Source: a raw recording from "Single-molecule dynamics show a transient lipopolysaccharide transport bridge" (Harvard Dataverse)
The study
The authors film single dye-labelled Lpt subunits (LptA to LptE), which carry LPS from the inner to the outer membrane, in bacteria inferred to be live Escherichia coli. The collection compares subunits and perturbations, including arabinose induction of LptC variants and LpxC inhibition, with controls.

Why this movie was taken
It is one of many recordings in an arabinose series (labels 0, 1, 5, 15, 30; concentrations unknown). Cells carry inducible LptC(G153R), a mutant with disrupted LptA binding, here at label 15. Yellow to white is labelled LptC, an inner-membrane-anchored subunit (tag and dye unknown; the record does not say explicitly whether the mutant copy is labelled). Blue is cell bodies from one inverted phase-contrast still taken about 58 s earlier and repeated, so it cannot show change and may be offset. TIRF lights only the coverslip side of cells. 150 frames, 0.10 s apart (0 to 15.2 s), from a 51 s recording; no stimulus during it. The crop is a spot-rich 30.7 µm square, 0.080 µm per pixel, smoothed and background-subtracted, with fixed contrast and no bleach or drift correction. Spots may bleach, blink, leave the lit zone or be dye on glass. Brightness and counts are not comparable between movies.

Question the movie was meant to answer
How do individual labelled LptC molecules behave over time in cells induced for LptC(G153R)?

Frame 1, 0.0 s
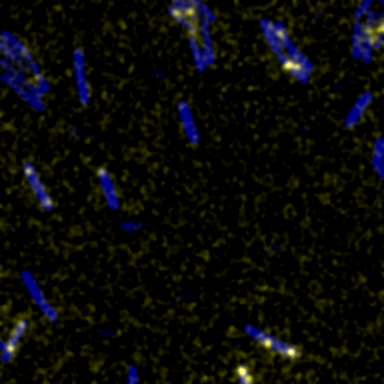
The envelope of these rod-shaped bacteria, inferred to be *E. coli*, has to move LPS from the inner membrane, where its synthesis finishes, to the outer surface. From other work, LptB2FG uses ATP to extract LPS from the inner membrane and passes it to LptC, which is held there by a single helix. LptC hands it to LptA, and LptA joins LptC to LptD/E in the outer membrane, forming a bridge across the periplasm. LptC locked into a bridge should barely move, whereas unbridged LptC should diffuse within the inner membrane. G153R weakens LptA binding, so induced mutant copies may leave more LptC unbridged, or may compete with wild-type LptC for LptB2FG; which copy carries the dye is uncertain.

At this instant labelled LptC is sparse and uneven between cells. One lone rod at lower right holds two compact spots, one near midcell and one at a pole, while several other rods show almost none, perhaps because few molecules are labelled or lit. Grouped cells along the top carry several brighter patches, which could be multiple molecules. A compact spot within 0.1 s suggests limited movement during the exposure, but only later frames can separate bound LptC from diffusing LptC, or from dye stuck on the glass.

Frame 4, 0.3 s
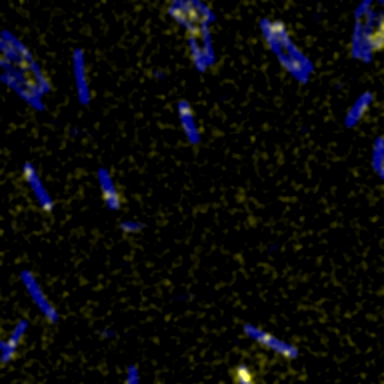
Labelled LptC seems to show more than one behaviour over these 0.3 s. In the lone lower-right rod, the midcell and polar molecules are re-detected in every frame within a few tenths of a micrometre. That fits bridge- or complex-bound LptC, but also slow diffusion in a crowded membrane, so confinement is not yet shown; the polar signal also dims by the end.

In the short rod left of centre, LptC signal leaves one pole, and by the next 0.1 s frame a fainter one lies about 2 µm away toward the other end. One molecule covering that distance would need an effective diffusion coefficient near 20 µm²/s, far above the 0.4 µm²/s measured for a single-helix inner-membrane protein (PMC4276291), so two molecules entering and leaving view are much more likely. In the paired cells at upper right, a bright spot present at 0 and 0.1 s is largely gone by 0.2 s, probably through bleaching, blinking or movement out of the lit zone. None of this yet reveals an effect of G153R.

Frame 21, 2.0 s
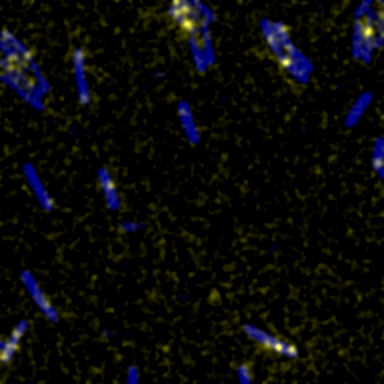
Labelled LptC lingers near midcell of the lone lower-right rod, but not tightly enough to call it held. It is found there in almost every frame from 0.3 to 2.0 s, yet it wanders over about 0.6 µm along the cell and nearly fades at 1.1 s. Diffusion at only 0.1 µm²/s would give a similar spread, so slow LptC, a loose attachment or successive molecules all fit. From 1.7 s another signal appears about 1 µm nearer the pole while the midcell one is still visible, so it is a separate molecule, not one released from midcell.

LptC in the upper-centre rod looks mobile: between 0.8 and 1.6 s it travels about 1.3 µm from midcell toward one pole in small steps, with one dark frame, as expected for the 0.4 µm²/s of a single-helix membrane protein (PMC4276291).

The bottom-edge rod's bright patch separates into two sites by 0.7 s before fading by 1.5 s, so it probably held several molecules. LptC also becomes visible in the lower-left and upper-left rods that looked nearly empty, so their earlier darkness did not mean they lacked labelled LptC. None of this isolates an effect of G153R.

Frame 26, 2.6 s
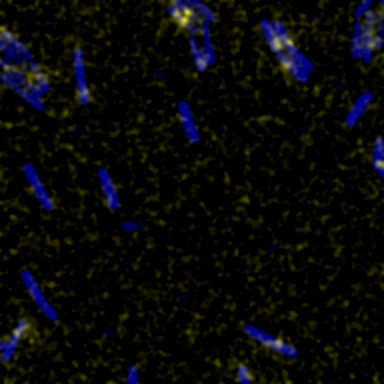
In the lone lower-right rod, labelled LptC near the pole and farther inward now behaves separately. The inner one is found in every frame from 2.0 to 2.6 s, wandering only about 0.3 to 0.4 µm. That fits LptC held in a bridge or an LptB2FG complex, but diffusion at about 0.1 µm²/s would give similar spread over 0.5 s. A third, weaker signal persists near midcell at 2.0 to 2.1 s alongside it, which confirms that the inner one is not the midcell molecule displaced. The polar one drops sharply after 2.1 s and is lost by 2.3 s with no clear movement inward, probably by bleaching or blinking.

LptC in the short rod left of centre likewise dims in place and is gone by 2.4 s. In the paired rods at upper right, one LptC spot holds within roughly 0.3 µm until 2.4 s, then fades, so slow LptC is not confined to one cell. A faint signal recurring away from any cell is a reminder that dye on glass can also look immobile.

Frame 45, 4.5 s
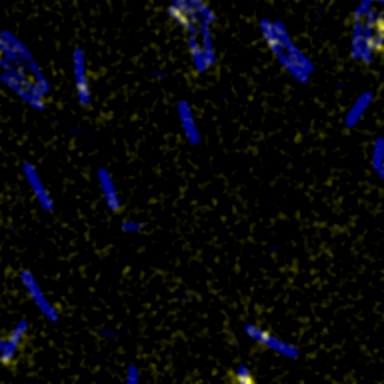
Labelled LptC now makes one of its clearest journeys. In the short rod left of centre it appears at one pole at 2.7 s, stays there to 2.9 s, then advances in every frame to lie about 1.9 µm down the cell by 3.6 s. It then lingers within about 0.4 µm until it vanishes after 4.3 s. The individual steps suit an inner-membrane protein diffusing at about 0.4 µm²/s without a bridge, although a run this long in one direction would be unusual for it. The stop could be LptC engaging a bridge or LptB2FG, but a fainter signal near the stopping site from 3.1 s means a second molecule may have taken over.

By contrast, LptC near one pole of the rod to its left stays put from 2.9 to 3.5 s, and in the paired upper-right rods one spot stays within about 0.5 µm from 3.2 to 4.2 s, then vanishes.

In the lone lower-right rod, LptC fades after 2.9 s, is only faint near midcell, and is bright again by 3.9 s on the other side of midcell, where it remains within about 0.2 µm along the cell to 4.5 s; its identity is lost. Renewed, brighter LptC in the bottom-edge rod suggests blinking or new arrivals, not depletion. G153R's effect remains unresolved.

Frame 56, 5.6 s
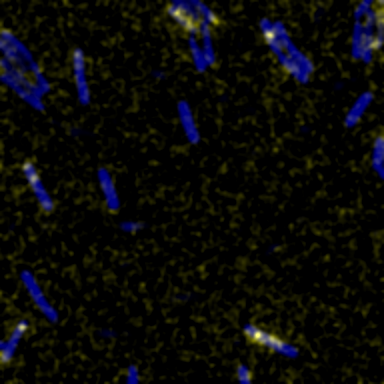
The lone lower-right rod carries more visible LptC than the one or two molecules followed so far. A single spot at 4.5 s gives way to a much brighter one about 0.6 µm away by 4.7 s, two sites at 4.9 s, and three separate sites along the cell at 5.4 s, one of them at the pole. New synthesis is too slow to explain this within a second, so existing LptC probably diffused round the inner membrane into the lit zone, or dark dyes recovered. The signals overlap and trade places, so linking them into tracks is unsafe. The site about 1.2 µm from the pole may have come from midcell after 4.9 s; it then holds within about 0.25 µm from 5.2 to 5.6 s while its neighbours change, hinting at restricted and mobile LptC in one cell.

In the paired upper-right cells, LptC brightens by 4.9 s and stays within about 0.4 µm to 5.6 s, fitting a bridge or LptB2FG complex, but too brief to exclude slow diffusion. The bottom-edge rod's LptC drops sharply by 4.7 s, probably by bleaching or blinking. G153R's contribution stays open.

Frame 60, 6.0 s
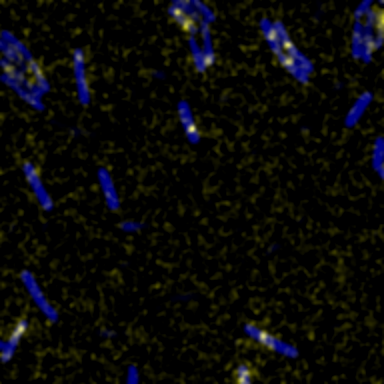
The polar-side LptC in the lone lower-right rod now looks less firmly held than I suggested. It shifts inward by about 0.4 µm between 5.6 and 6.0 s, in small same-direction steps, dimming at 5.9 s and brightening again at 6.0 s. If this is one molecule, a few tenths of a µm²/s would explain it, as expected for LptC diffusing in the inner membrane. The dip and recovery argue against simple bleaching and fit blinking or partial exit from the lit zone. Its neighbour, distinct at 5.8 s, is nearly lost by 5.9 s.

In the paired upper-right cells, two further LptC sites become clear by 5.9 s and hold into 6.0 s, too briefly to call bound. LptC also appears in the previously empty upper-centre rod, faint at 5.9 s and strong at 6.0 s, and returns to the bottom-edge rod by 5.8 s, while the left-hand rod fades. Such gains probably reflect existing molecules entering view or dyes recovering. G153R's role stays open.

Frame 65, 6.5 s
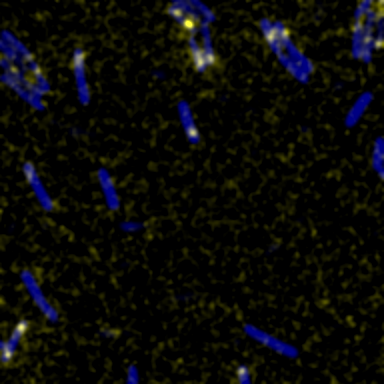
Labelled LptC in the lone lower-right rod stops its inward shift. It stays within about 0.25 µm from 6.0 to 6.3 s, dims where it sits and is gone by 6.5 s. Loss in place favours bleaching or blinking over diffusion out of view. The pause could mean LptC engaged a bridge or LptB2FG, but diffusion at 0.1 µm²/s could also keep it this close for 0.3 s.

LptC in the upper-centre rod persists despite dimming at 6.3 to 6.4 s, ending about 0.3 µm nearer the pole, as slow membrane diffusion would allow. In the lower-left cell, LptC moves slightly toward the tip, then holds there from 6.2 s, where the curved pole itself could limit its apparent spread. A separate site flares near the opposite end at 6.4 s, too suddenly to be the same molecule.

The two newer sites in the paired upper-right cells are lost by 6.3 s, so they were not lasting attachments. The older LptC nearer one end is still there at 6.5 s, within about 0.4 µm since 4.7 s, longer than even slow diffusion at 0.1 µm²/s would usually allow, though molecules could have exchanged. G153R's role remains unresolved.

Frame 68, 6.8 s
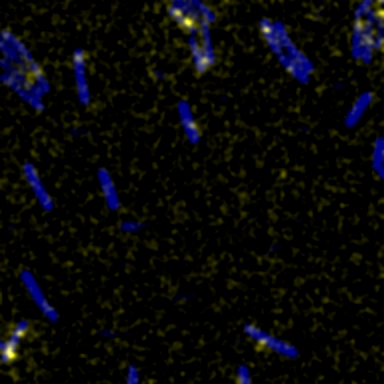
Labelled LptC near the lower-left cell's tip looks mobile rather than held. It leaves the pole in small inward steps, about 0.4 to 0.5 µm from 6.5 to 6.8 s, and dims only at the end. As one molecule, that implies a few tenths of a µm²/s, as expected for unbridged LptC in the inner membrane. This weakens any reading of its earlier pause as lasting attachment. The signal near the cell's other end brightens meanwhile, so it is probably separate LptC.

LptC in the upper-centre rod also reverses, ending about 0.5 µm back toward midcell after a fainter stage at 6.7 s. Back-and-forth travel fits diffusion, though the dimming leaves identity uncertain.

The left-hand and bottom-edge rods lose their LptC by 6.8 s, probably through bleaching, blinking or leaving the lit zone, while LptC reappears in the lone lower-right rod about half a micrometre from midcell. In the paired upper-right cells, the long-staying LptC shifts about 0.6 µm toward the cell end by 6.8 s, so its long stay need not have been firm attachment. G153R's share remains unknown.

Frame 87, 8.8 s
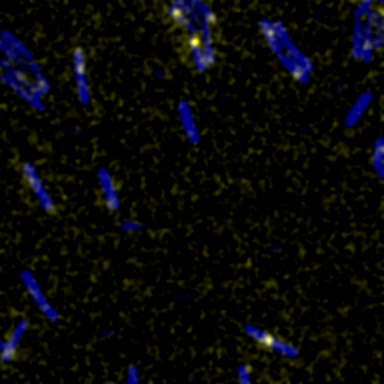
Labelled LptC shows both mobile and restricted behaviour within single rods. In the left-hand rod it stays within about 0.25 µm along the cell until 7.3 s, as it has since 6.0 s apart from a dark frame, then shifts about 0.6 µm inward by 7.7 s and lingers again. If that is one molecule, it paused, possibly on LptB2FG or a bridge, and then moved on. In the upper-left rod LptC leaves the pole, moving inward about 0.9 µm from 8.2 to 8.8 s, as expected for unbridged LptC at a few tenths of a µm²/s.

In the lone lower-right rod, LptC dims at 7.4 s and recovers, then moves about 0.6 µm from 8.2 s to reach midcell by 8.6 s and remains there to 8.8 s. Two signals are visible at 8.3 s, so arrival and pause may belong to different molecules.

LptC at one end of the top-centre cell group looks fixed within about 0.2 µm from 7.4 to 8.8 s, but that patch has been lit in every frame so far. Crowded molecules or adsorbed dye could explain it, so it is weak evidence for one held LptC. The upper-centre rod is dark after 7.0 s, fitting bleaching or exit. G153R's effect stays unresolved.

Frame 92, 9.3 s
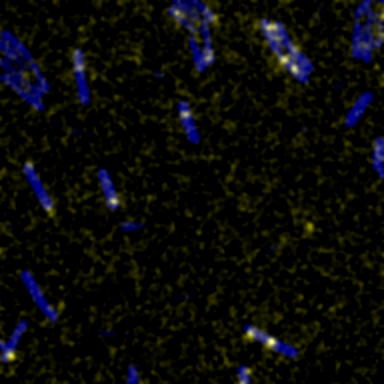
Labelled LptC looks restricted at midcell in the lone lower-right rod. Despite a dip at 9.0 s it stays within about 0.25 µm through 9.3 s, as it has since arriving near 8.6 s, fitting attachment to a bridge or LptB2FG. Other LptC nearer the pole appears by 9.0 s and lies about 0.4 µm outward by 9.3 s, so restricted and mobile copies share the cell. LptC near one pole of the short rod left of centre also moves little, but half a second cannot exclude slow diffusion.

In the top-centre group, one bright LptC spot fades in place by 9.1 s, probably by bleaching or blinking. Another holds within about 0.3 µm to 9.2 s before dimming, though its patch is continually lit and may contain several molecules. In the paired upper-right cells, LptC moves inward about 0.6 µm after 9.0 s, if it is one molecule, as a second site flares.

The upper-centre rod regains LptC at 9.2 s, so its darkness did not mean that all its label had bleached. G153R's effect stays unresolved.

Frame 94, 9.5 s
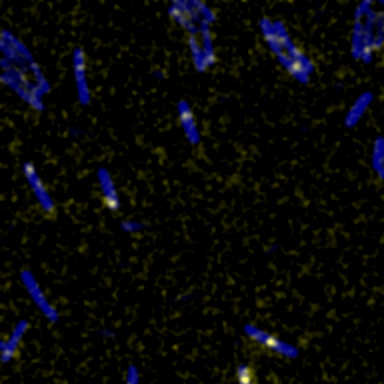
Labelled LptC in the lone lower-right rod shows restricted and probably mobile behaviour side by side. The near-midcell molecule stays within about 0.15 µm from 9.3 to 9.5 s, extending a stay of nearly a second since 8.6 s, all within about 0.3 µm. Diffusion at 0.1 µm²/s would seldom stay that close, so this is among the best cases here for a bridge or LptB2FG complex, although other molecules nearby keep identity uncertain. The pole-side one lies about 0.4 µm inward by 9.4 s, dimmer, and is almost gone at 9.5 s. That step is within reach of unbridged LptC diffusing in the inner membrane, but rests on one weak detection.

LptC in the upper-centre rod and the short rod left of centre moves no more than about 0.3 µm, too briefly to call bound. In the lower-left cell, LptC drops sharply in place after 9.4 s, as bleaching or blinking would cause; a spot away from any cell, probably dye on glass, disappears the same way. The bottom-edge rod flares at 9.4 s, too fast for new synthesis. G153R's effect stays unresolved.

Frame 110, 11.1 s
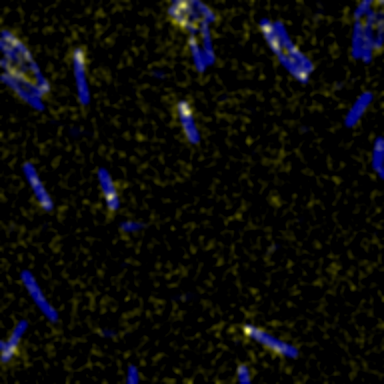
Labelled LptC in the left-hand rod now crosses its membrane slowly: from near one pole at 9.5 s it lies about 1.1 µm farther along by 11.1 s, in mostly small inward steps. Unbridged LptC diffusing freely could do this.

The upper-centre rod is almost dark at 9.8 s, shows LptC near one pole at 10.0 s and about 1.2 µm inward by 10.2 to 10.3 s. The two sites are present together at 10.2 and 10.6 s, so the apparent jump is two molecules, not one. By 10.8 s a single bright signal lies between them, as if both had diffused together or one had gone dark.

LptC near one end of the short rod left of centre creeps about 0.5 µm inward by 11.1 s, so it is slow but not fixed. In the upper-left rod LptC leaves the pole after 10.3 s, reaching about 0.7 µm inward by 10.8 s and then drifting partly back, which argues against firm polar attachment.

In the lone lower-right rod the near-midcell stay ends by 9.7 s. LptC reappears at 10.6 s as two signals, about 0.5 and 1.4 µm from that site, and a third lights up at the pole from 10.9 s. The lower-left cell's LptC is bright again at 9.8 and 10.6 s, favouring blinking or replacement. G153R's effect stays unresolved.

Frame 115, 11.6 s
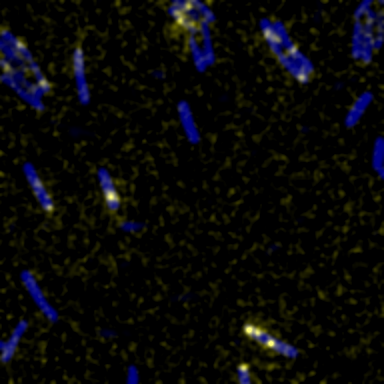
Labelled LptC in the lone lower-right rod becomes more plural. The polar site holds within about 0.25 µm, while a second signal about 0.6 µm inward, already distinct when the polar one lit up, keeps returning beside it. They are therefore two molecules or groups, not one that has left the pole. A third, near midcell, is faint at 11.4 s and bright from 11.5 s, about 2 µm from the pole; it more likely entered the lit zone or recovered from a dark state.

In the upper-centre rod, the LptC signal shifts to the pole by 11.2 s, dims in place at 11.4 s and is gone at 11.5 s, favouring bleaching or blinking. Polar LptC in the upper-left rod also weakens without moving far, so neither loss shows release from a bridge.

LptC in the short rod left of centre stays within about 0.1 µm along the cell despite fluctuating, modestly favouring a bridge or LptB2FG complex over the slow creep it showed before. G153R's effect stays unresolved.

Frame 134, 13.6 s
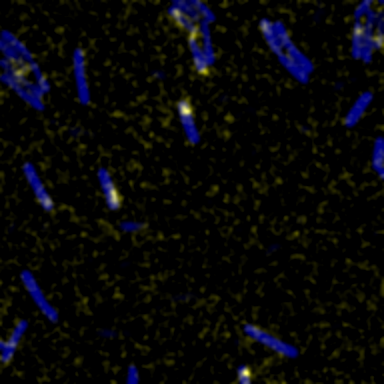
Labelled LptC in the short rod left of centre gives the longest well-confined stay along a lone rod. It keeps within about 0.2 µm along the cell from 11.6 to 12.6 s, as it has since 11.1 s, where free diffusion at 0.1 µm²/s would typically spread it about 0.5 µm. It shifts somewhat across the cell's width, so a bridge or LptB2FG complex gains support without rigid fixation being shown. At 12.8 to 12.9 s two sites about 0.6 µm apart are visible, and the combined signal then shifts, so the stay cannot be assigned securely to one molecule.

In the lone lower-right rod, polar LptC gives way at 11.9 s to one very bright signal about 0.5 µm inward, possibly two molecules overlapping. A separate signal then holds near midcell within about 0.15 µm along the cell from 12.3 to 13.0 s, another short stay, while polar LptC comes and goes. The rod is dim from 13.2 s, probably by bleaching, blinking or exit.

The left-hand rod's LptC completes its slow crossing, about 2 µm from where it started near the pole, by 12.3 s and is then lost. LptC lingers near one pole of the upper-centre rod from 12.2 to 13.1 s and flares there at 13.6 s, while in the bottom-edge rod it moves only a few tenths of a micrometre. G153R's effect stays unresolved.

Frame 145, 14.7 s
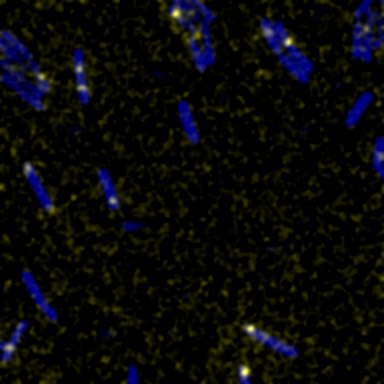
Labelled LptC in the short rod left of centre again shows at least two molecules: the elongated signal resolves at 13.7 to 14.0 s into two sites about 1 µm apart, then closes to one by 14.3 s that moves about 0.3 µm poleward and pauses. Molecules trading places could therefore lengthen any apparent stay in this rod.

In the lone lower-right rod LptC returns near the pole, so its darkness was not complete bleaching. It holds within about 0.1 µm from 14.0 to 14.3 s, then steps about 0.5 µm to the pole by 14.5 s and remains there to 14.7 s. This suggests a brief pause followed by diffusion. A second signal, about 1.1 µm inward at 14.5 s and weaker by 14.7 s, is probably another molecule coming into view.

Polar LptC in the upper-centre rod has faded by 14.1 s and reappears near the same site at 14.5 s, fitting blinking while held or replacement. The left-hand rod shows separate LptC at both poles, where curvature may limit spread. G153R's effect stays unresolved.

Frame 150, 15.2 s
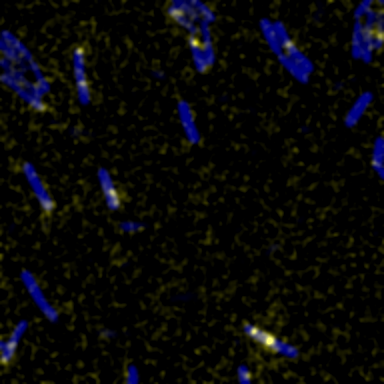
Labelled LptC in the lone lower-right rod splits into at least three signals by 15.0 s, again with mixed behaviour. The polar one stays within about 0.1 µm to 14.9 s, dims, and is then found slightly farther inward in each frame, about 0.35 µm from its old site by 15.2 s, as a molecule diffusing away would be. Near midcell, LptC appears at 14.8 s, is joined by a neighbour about 0.6 to 0.8 µm poleward by 14.9 s, and remains within about 0.3 µm to 15.2 s. A bridge or LptB2FG could hold it, but 0.4 s does not exclude slow diffusion, and the close neighbours make identity uncertain.

LptC in the short rod left of centre, in one signal until 14.9 s, lies about 0.6 µm farther inward by 15.2 s, but a second site remains near the pole, so this may be two molecules separating and not one diffusing. In the paired upper-right cells LptC nearly disappears at 15.1 s and returns within about 0.3 µm, fitting blinking while held or replacement. The bottom-edge rod's LptC drops sharply after 14.9 s.

Over this clip, brief dwells and mobility coexist; without the other induction levels, G153R's effect cannot be separated.

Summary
LPS must cross the periplasm. From other work, LptB2FG extracts it from the inner membrane and passes it through LptC to LptA and LptD/E. LptC held in such a bridge should barely move, while unbridged LptC should diffuse; a single-helix inner-membrane protein moves at about 0.4 µm²/s (PMC4276291).

Labelled LptC was sparse in the lone rods and did both kinds of thing. Some lingered: in the lone lower-right rod at midcell (8.6 to 9.6 and 12.3 to 13.0 s), in the left-hand rod (6.0 to 7.3 s) and in the short rod left of centre (11.1 to 12.6 s). Some apparently travelled: 1.3 µm in the upper-centre rod (0.8 to 1.6 s), 1.9 µm in the short rod left of centre (2.8 to 3.6 s), 0.9 µm in the upper-left rod (8.2 to 8.8 s) and about 2 µm slowly along the left-hand rod (9.5 to 12.3 s). Many stays ended by dimming in place, probably bleaching or blinking and not release. LptC repeatedly reappeared in dark cells, too fast for new synthesis, so existing molecules probably entered view or recovered. Several signals resolved into multiple molecules (1.7 to 2.1, 10.6, 12.8 to 12.9, 13.7 to 14.0, 15.2 s).

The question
Partly. In these induced cells, individual LptC signals are either restricted for roughly 0.7 to 1.5 s or mobile over 0.5 to 2 µm, sometimes in the same rod. The most compact stay is at midcell of the lone lower-right rod (8.6 to 9.6 s, about 0.3 µm); the longest well-confined one along a lone rod, 11.1 to 12.6 s, ends with two molecules resolving. The midcell signal at 0.3 to 2.0 s wanders 0.6 µm, and the top-centre patch is lit throughout, so neither shows one held molecule. Possible switches of state, stopping after travel (2.7 to 4.3 and 8.2 to 9.6 s) and moving on after a stay (left-hand rod, 7.3 to 7.7 s), remain insecure because of blinking and neighbours.

The movie cannot say whether G153R shortens dwells or frees LptC. Two uninduced recordings also show pauses of a second or more and travel. Linking spots crudely gave an apparent 0.06 to 0.08 µm²/s at labels 0, 1 and 15, but this favours slow molecules and cannot exclude a difference. A proper answer needs many cells, tracking statistics and knowledge of which copy is labelled.

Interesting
1. LptC pauses near midcell in the lone lower-right rod (8.6 to 9.6, 12.3 to 13.0 s). Bridges might be favoured at a future division site, but LptC occupies much of that rod, and the left-hand rod rarely shows it at midcell. Low confidence. Test by mapping localisations in many cells alongside FtsZ and LptD.

2. LptC often appears at or near poles (both ends of the left-hand rod, the upper-left rod), yet hardly at the far end of the upper-centre rod. This could be polar retention, or merely curved membrane confining the projected signal. Low confidence. Compare with a freely diffusing single-helix membrane protein, using 3D tracking and simulated diffusion.

3. Cells differ in visible LptC. The isolated short rod at the right shows it only from 0.2 to 0.7 s and the lower-left long rod mainly before 2.1 s, as if one or a few labelled molecules then bleached or left view; the lone lower-right rod keeps regaining signal, even after going dark from 9.7 to 10.4 s. Uneven expression, labelling or TIRF contact could each explain this. Low confidence in the cause. Test with total-LptC staining, an induction reporter and epifluorescence of the same cells.

